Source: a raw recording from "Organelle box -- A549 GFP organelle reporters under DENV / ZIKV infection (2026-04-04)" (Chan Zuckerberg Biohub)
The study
Live A549 human lung adenocarcinoma cells, each well carrying one GFP-tagged organelle marker, were imaged in 3D every 6 h on a spinning-disk confocal, uninfected or infected with Dengue or Zika virus, generally one well per condition.

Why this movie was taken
It is one of nine fields from the Zika well (D3) of the EDC4 line, part of a collection for comparing organelle markers across conditions; it was not chosen for what it shows. Uninfected (D1) and Dengue (D2) wells were filmed alike. Left panel: GFP-tagged EDC4, a P-body marker, as a maximum projection that may not span the whole cell depth, reduced in size, gamma 0.7, fixed contrast; the brightest parts can saturate. Right: label-free phase of the same field, one plane. 0.352 µm per pixel. Five frames, at 0, 6, 12, 18 and 24 h after the first; filming began a few hours after virus was added, dose not given. No channel reports which cells are infected. Bleaching, drift and focus are uncorrected, and cells can move, divide or detach unseen between frames. Fields may overlap and are not independent replicates.

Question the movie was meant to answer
In the Zika-treated well, do the EDC4 signal and its distribution, or the cells' shape and number, change over 24 h, and if so how?

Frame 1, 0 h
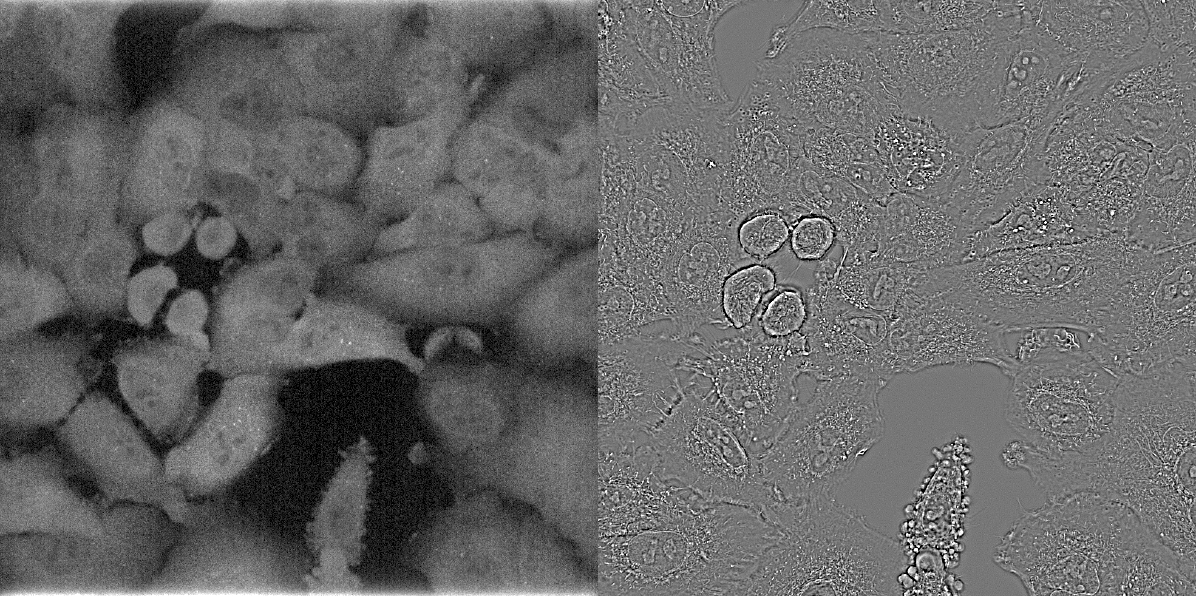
These are A549 lung epithelial cells carrying GFP-tagged EDC4, a scaffold that helps bring the decapping enzyme DCP2 and its activator DCP1 together so that mRNAs can lose their caps and be degraded by XRN1. EDC4 exchanges between a soluble pool and P-bodies, cytoplasmic RNA-protein condensates that hold decay factors and repressed mRNAs. Zika's RNA genome is translated and copied in the cytoplasm, and in other work flaviviral RNA stalls XRN1 and infection can disperse P-bodies or divert their components. The experiment asks whether EDC4 or the cells change as infection could progress.

At this start, most EDC4 is diffuse. Only a few small puncta, probably P-bodies, stand out, mainly in the cells bordering the large gap; weak tagging and haze from thick cells could hide others. Nuclei are faintly outlined, with darker spots that match nucleoli.

Most cells are spread, with intact nuclei and granular cytoplasm in phase, in a nearly continuous sheet. Four rounded cells cluster at a small opening, either dividing or losing adhesion, and a narrow cell in the large gap is covered in blebs, suggesting stress or death. A few hours after virus addition is early for Zika-induced killing, so this may be background loss; nothing here identifies infected cells.

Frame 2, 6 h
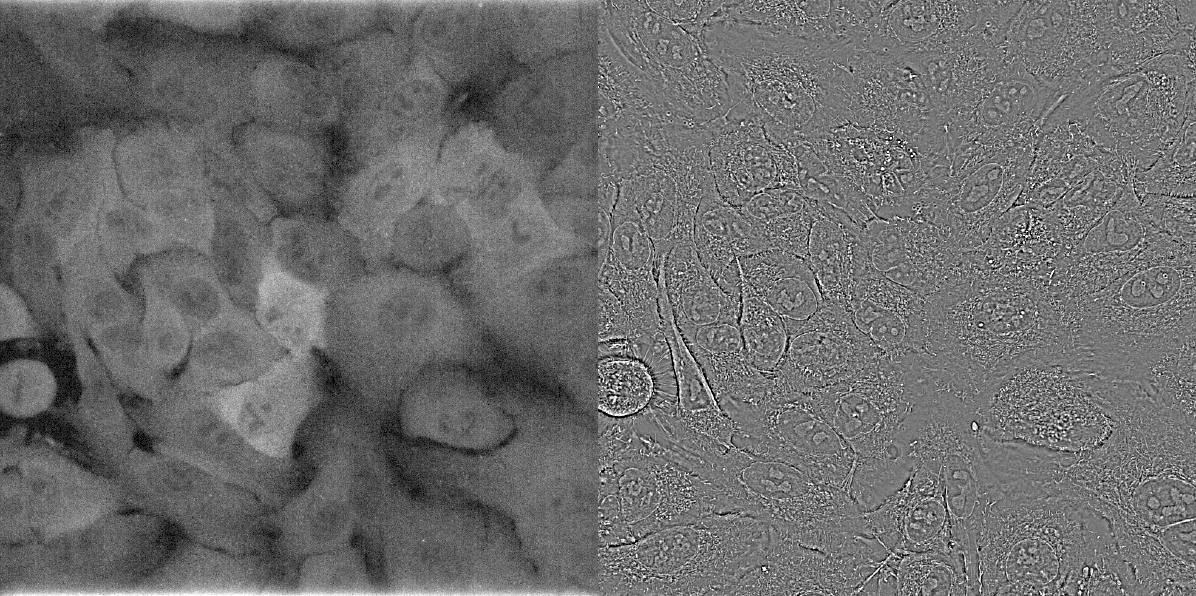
The monolayer is closing rather than breaking down. Cells have spread or migrated into the large gap, leaving only narrow spaces, and no broad rounding or loss is visible. The four rounded cells are gone, and a group of compact, flattened cells occupies that area. They were probably two pairs of daughters re-spreading after mitosis, which weakens the loss-of-adhesion reading, though six unseen hours leave detachment possible. A newly rounded cell at the sheet's edge has a thin EDC4-poor bar across its middle, consistent with a metaphase plate. The blebbing cell is no longer recognisable; it may have detached or recovered.

EDC4 remains mostly diffuse, and the puncta near the former gap are no longer evident. P-bodies may have dissolved, but cell movement, focus or haze could also hide them. Two touching cells have brighter diffuse EDC4, perhaps sisters sharing higher expression or simply thicker cells. Nothing yet points specifically to Zika.

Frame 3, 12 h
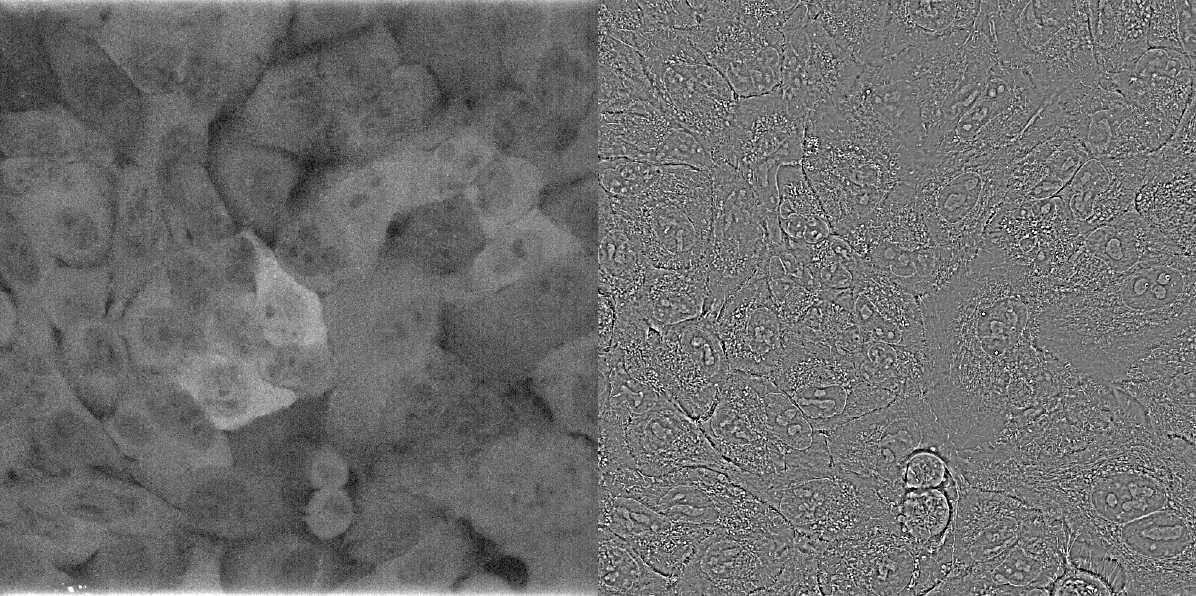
The sheet keeps proliferating and packing in, with no sign of Zika-induced killing. Cells have closed the narrow spaces left at 6 h. The rounded cell at the sheet's edge is gone, and attached, flattened cells fill its place, so it probably divided and its daughters re-spread, though that happened unseen. Two new rounded cells now press together, probably daughters late in division. Their unequal size leaves dying or detaching cells possible, but they carry at most a few small surface blebs, which daughters also form at cytokinesis. Another cell, at the field's border, has rounded up with thin fibres still tethering it, as mitotic cells often do.

EDC4 remains mainly diffuse and paler over nucleoli, and almost no cell in full view has clear P-bodies. The exception is cut off by the field's lower border, where a few intensely bright spots have appeared, probably P-bodies in a cell mostly out of view. Condensation therefore varies strongly from cell to cell. The two EDC4-bright cells have changed shape and moved slightly apart, with a dimmer neighbour between them, yet both keep nearly all their brightness. That favours stable, perhaps inherited, higher expression over thickness alone. Virus may be replicating without a visible effect, or few cells may be infected.

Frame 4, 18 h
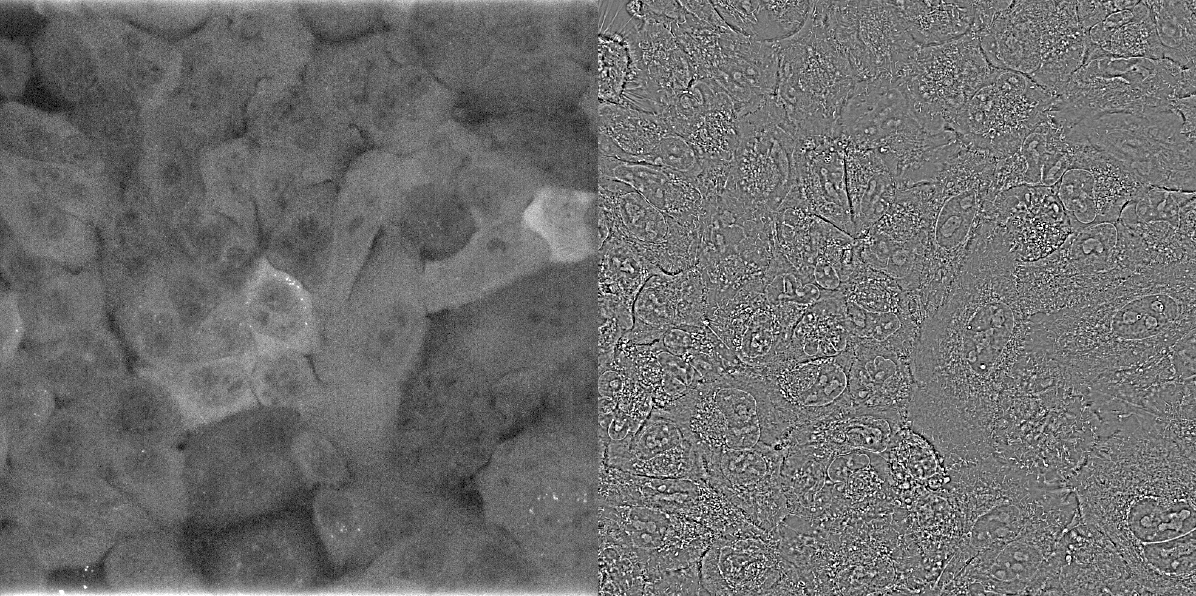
EDC4 has become visibly punctate in a minority of cells. The upper of the two bright cells now carries a row of small spots in the thin cytoplasm between its nucleus and one edge, where at 12 h it was almost smooth; spots also appear in a few cells toward the field's left and lower right. At the lower border, bright spots persist in a cell with little diffuse EDC4. Most neighbours stay diffuse. The new spots are probably P-bodies assembling as repressed mRNA and decay factors condense, perhaps with stress, crowding or cell-cycle stage. Autofluorescent vesicles or better focus could contribute. This is not the dispersal reported for West Nile and dengue infections (PMC6513825), and a strongly punctate, EDC4-dim cell also occurs in an uninfected field, so spots alone do not mark infection.

The upper bright cell has dimmed by about a fifth and the lower by less than a tenth, while the field as a whole kept its brightness. Bleaching alone therefore does not explain the upper cell's loss; lower expression or a changed shape could, but so few spots could hardly absorb that much EDC4. Another bright cell at the right border probably moved in.

The rounded pair has not re-spread equally. The lower cell has flattened and holds a cluster of EDC4 spots, but the upper remains compact, coarsely granular and blebbed along one edge. Division is still likely, though one daughter may be unhealthy. The sheet remains confluent.

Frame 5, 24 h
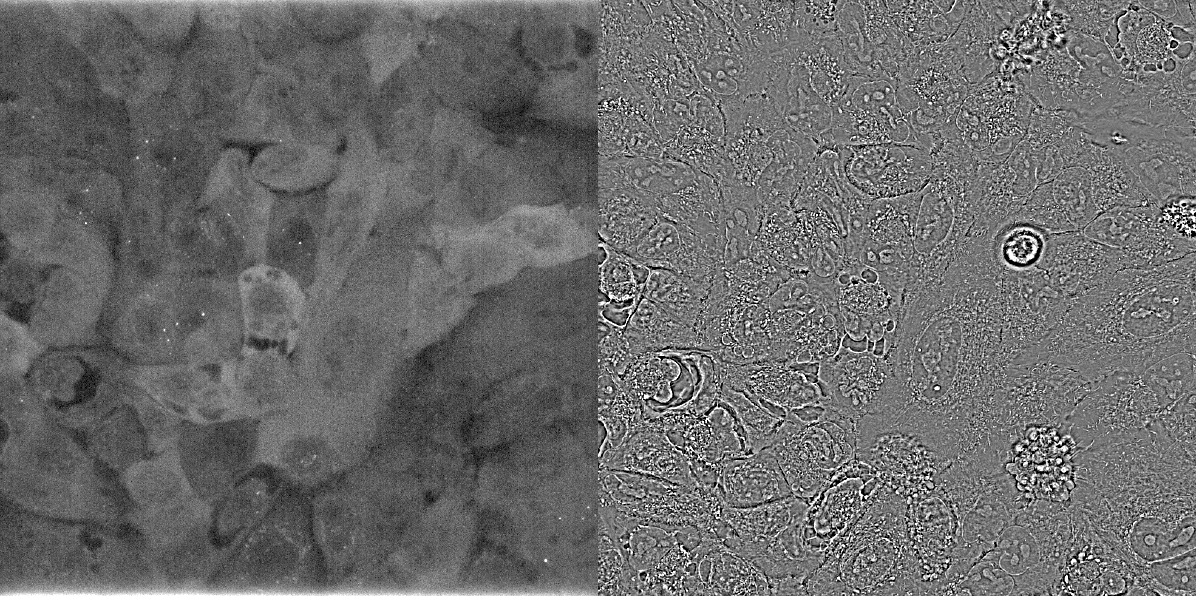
The culture has changed abruptly: several cells now contain large vacuoles, and dead or dying cells have appeared. The upper EDC4-bright cell carries smooth, round, EDC4-poor compartments around its nucleus and a fused row of them along its border with a neighbour. Its lower partner has similar holes. Further left, a crescent-shaped space up to about 9 µm wide curves around a lobed, granular body that could be that cell's shrunken centre or an engulfed neighbour; a similar space below it may lie outside a retracting cell. Phase shows matching clear vesicles in the bright cells and in a cell near the upper right corner.

In other work, Zika swells the ER into such vacuoles before a paraptosis-like death (PMC6971992), and infected A549 cultures begin to change shape at about 24 h (PMC9431523). Vacuolated cells and blebbed remnants also appear at this time in another field of this Zika well, whereas an equally confluent uninfected field lacks both. Form, timing and that comparison favour infection taking hold. Swollen endosomes, or a difference between single wells, remain possible.

At least two cells have become clusters of blebs, a third granular cluster is cut by the right border, and one small body is rounded and refractile. The clearest blebbed cell adds little EDC4 signal, perhaps because it leaked cytosol or lies above the imaged depth. No hole has opened in the sheet beneath it, so it was probably extruded or settled there from elsewhere.

The upper bright cell has lost its row of puncta, while bright separate spots now stand out in other cells, so P-bodies vary between cells without uniform dispersal.

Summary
EDC4 scaffolds mRNA decapping and moves between a soluble cytoplasmic pool and P-bodies. In these A549 cells it stayed mostly diffuse throughout. At 0 h a few faint puncta lay near a large gap, where one cell was blebbing. By 6 h the sheet had spread into the gap, and four rounded cells had given way to compact, flattened ones, probably after mitosis. At 12 h the sheet was closed and held a rounded pair, probably late in division; bright EDC4 spots had appeared in one cell at the border. By 18 h one of the pair had flattened, while the other stayed compact and blebbed. Small EDC4 spots, probably P-bodies, appeared in a minority of cells, including one of two neighbours with high diffuse EDC4. By 24 h both of those neighbours and several other cells contained large EDC4-poor compartments, at least two cells had broken into blebs, and one small body was rounded and refractile. Most of the sheet remained attached. Late Zika-driven swelling of the ER would fit this, but nothing in the movie shows which cells were infected.

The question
Partly. Cell shape clearly changes: the cell-free area falls from about 9% to almost none by 12 h, then large vacuoles and dead or dying cells appear at 24 h. Cell number probably rises early, though I did not count cells and divisions fell between frames. EDC4 distribution changes modestly: clear spots were few at 0 h, almost absent at 6 and 12 h, and found in several cells at 18 and 24 h, with no uniform dispersal. Overall EDC4 brightness is steady from 6 to 18 h and about 8% lower at 24 h, which bleaching or focus could explain. The upper bright cell dims by about a fifth between 12 and 18 h while the field does not, so that is not simple bleaching.

Other fields help. Two more from the Zika well also gain spots after 12 h, and one of them clearly shows the same large vacuoles and blebbed cells at 24 h. A confluent uninfected field shows no such spot increase, large vacuoles or blebbed clusters at 24 h, though one of its cells is strongly punctate throughout. A Dengue field shows only a slight spot increase and an isolated vacuole-like hole. A second uninfected field lost comparable focus and cannot be used for this. The contrast favours an effect of Zika on cell shape and perhaps on EDC4 spots, but it rests on one well per condition and no infection marker.

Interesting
1. Both EDC4-bright neighbours became vacuolated by 24 h. If they are sisters, they may share an inherited infection or susceptibility, or high EDC4 may matter; with one pair, coincidence is plausible. Low confidence. Lineage tracking from earlier, followed by staining for viral envelope or double-stranded RNA, would test this.

2. The clearest crescent-shaped space at 24 h curves around a lobed, granular body, so it could be one cell inside another (entosis, favoured by crowding) rather than swollen ER. Low to moderate confidence. Membrane and nuclear labels in 3D would separate them: two nuclei and an enclosed plasma membrane indicate cell-in-cell, while ER markers lining the space indicate ER vacuoles.

3. The upper bright cell had puncta and had dimmed at 18 h, then had lost the puncta once vacuolated at 24 h. P-bodies may form and dissolve before visible damage, or the spots may be vesicles or have left focus. Low confidence. Imaging every few minutes with DDX6 or DCP1A and a Zika reporter would test the order.

